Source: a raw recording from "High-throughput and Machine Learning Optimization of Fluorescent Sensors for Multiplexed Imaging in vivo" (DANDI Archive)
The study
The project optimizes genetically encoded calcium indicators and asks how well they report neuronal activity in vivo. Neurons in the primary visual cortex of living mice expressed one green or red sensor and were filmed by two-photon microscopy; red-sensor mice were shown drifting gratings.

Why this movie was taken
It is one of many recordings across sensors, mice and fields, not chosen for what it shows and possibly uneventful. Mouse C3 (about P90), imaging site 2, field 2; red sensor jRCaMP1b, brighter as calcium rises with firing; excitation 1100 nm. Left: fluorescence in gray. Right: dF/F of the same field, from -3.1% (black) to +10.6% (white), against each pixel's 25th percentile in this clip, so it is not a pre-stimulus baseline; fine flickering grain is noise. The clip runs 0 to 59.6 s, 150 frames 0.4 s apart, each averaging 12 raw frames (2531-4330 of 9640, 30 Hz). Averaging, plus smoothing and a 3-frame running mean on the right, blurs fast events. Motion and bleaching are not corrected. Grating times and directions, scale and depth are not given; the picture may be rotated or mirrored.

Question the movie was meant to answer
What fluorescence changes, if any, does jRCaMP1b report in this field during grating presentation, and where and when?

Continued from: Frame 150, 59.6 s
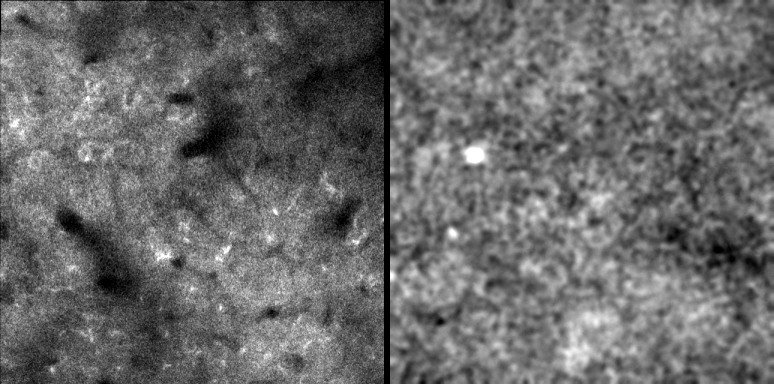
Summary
In this patch of mouse visual cortex, ring-shaped cell bodies lie in a dense neuropil of axons and dendrites whose pooled calcium jRCaMP1b reports. Firing opens calcium channels, calcium brightens the sensor, and clearance plus sensor kinetics set the decay, about 0.5 s to halve after gratings in other work (PMC4846379).

Over 59.6 s the neuropil went through eight shared rises of 3–5%, nearly synchronous across the field. The first was already under way at the start; later main climbs began near 8, 16, 24, 32, 40, 48 and 56 s. Most stayed raised for three to four seconds, several with a second hump, and then fell, with low periods such as 13.2–15.2, 28.8–31.6 and 45.2–47.6 s. The last was still raised at the end.

Compact structures, probably cell bodies or process clusters, followed their own timing: left of the right-hand vessel at 33–36 s, in the upper-left neuropil at 40.8–44.4 s, and above the diagonal vessel near 12 s and from 58.4 s. The tissue stayed in register and equally sharp, so movement does not explain these changes.

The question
JRCaMP1b reports repeated, field-wide neuropil rises eight seconds apart, plus sparse local transients. The 32.8 s frame shows a shared rise and 45.2 s shows low neuropil with only a trace of the upper-left transient. At 59.6 s a strong compact signal lies over a ring-shaped cell body. At 16.4 s the neuropil is rising while a patch below and left of the right-hand vessel fails to.

The rises are very probably grating responses. Other recordings from this mouse, clipped at different moments, show rises on the same eight-second timing counted from each recording's start, as the published schedule of 4 s gray then 4 s grating predicts (PMC4846379), and each climb here is steepest within about a second of the predicted onset. A free-running internal rhythm would not align this way. Reliable, coherent neuropil responses to gratings are known in mouse V1 (PMC5519560). Directions are not given, so tuning cannot be measured directly.

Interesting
First, local response patterns resemble each other more four cycles (32 s) apart than two, three or five apart, here and in the other recordings. Spots left of the right-hand vessel (0.4–1.6 and 33–36 s), beside the diagonal vessel's tip (16–20 and 48.4–49.2 s) and near the upper-right edge (24–28 and 56.8–58.4 s) repeat this way. If directions advanced in 45° steps, four cycles would bring back the same orientation, so these could be orientation-tuned cells. The order is a guess; stimulus logs would test it.

Second, the cell body above the diagonal vessel fires late, most strongly near 12 s and from 58.4 s, more weakly around 41–44, 49 and 52 s. Its strong responses begin before the predicted grating offset, so delayed excitation or release from inhibition is likelier than an offset response. Traces aligned to grating times would decide.

Third, two separate patches near the right-hand vessel lagged: one below and left of it during the third to fifth rises, another below it from about 54 s. The in-plane vessel kept its width. Absorption by a dilated vessel above the plane or weaker local activity could explain them; confidence is low. Imaging a calcium-insensitive fluorophore alongside would distinguish these.

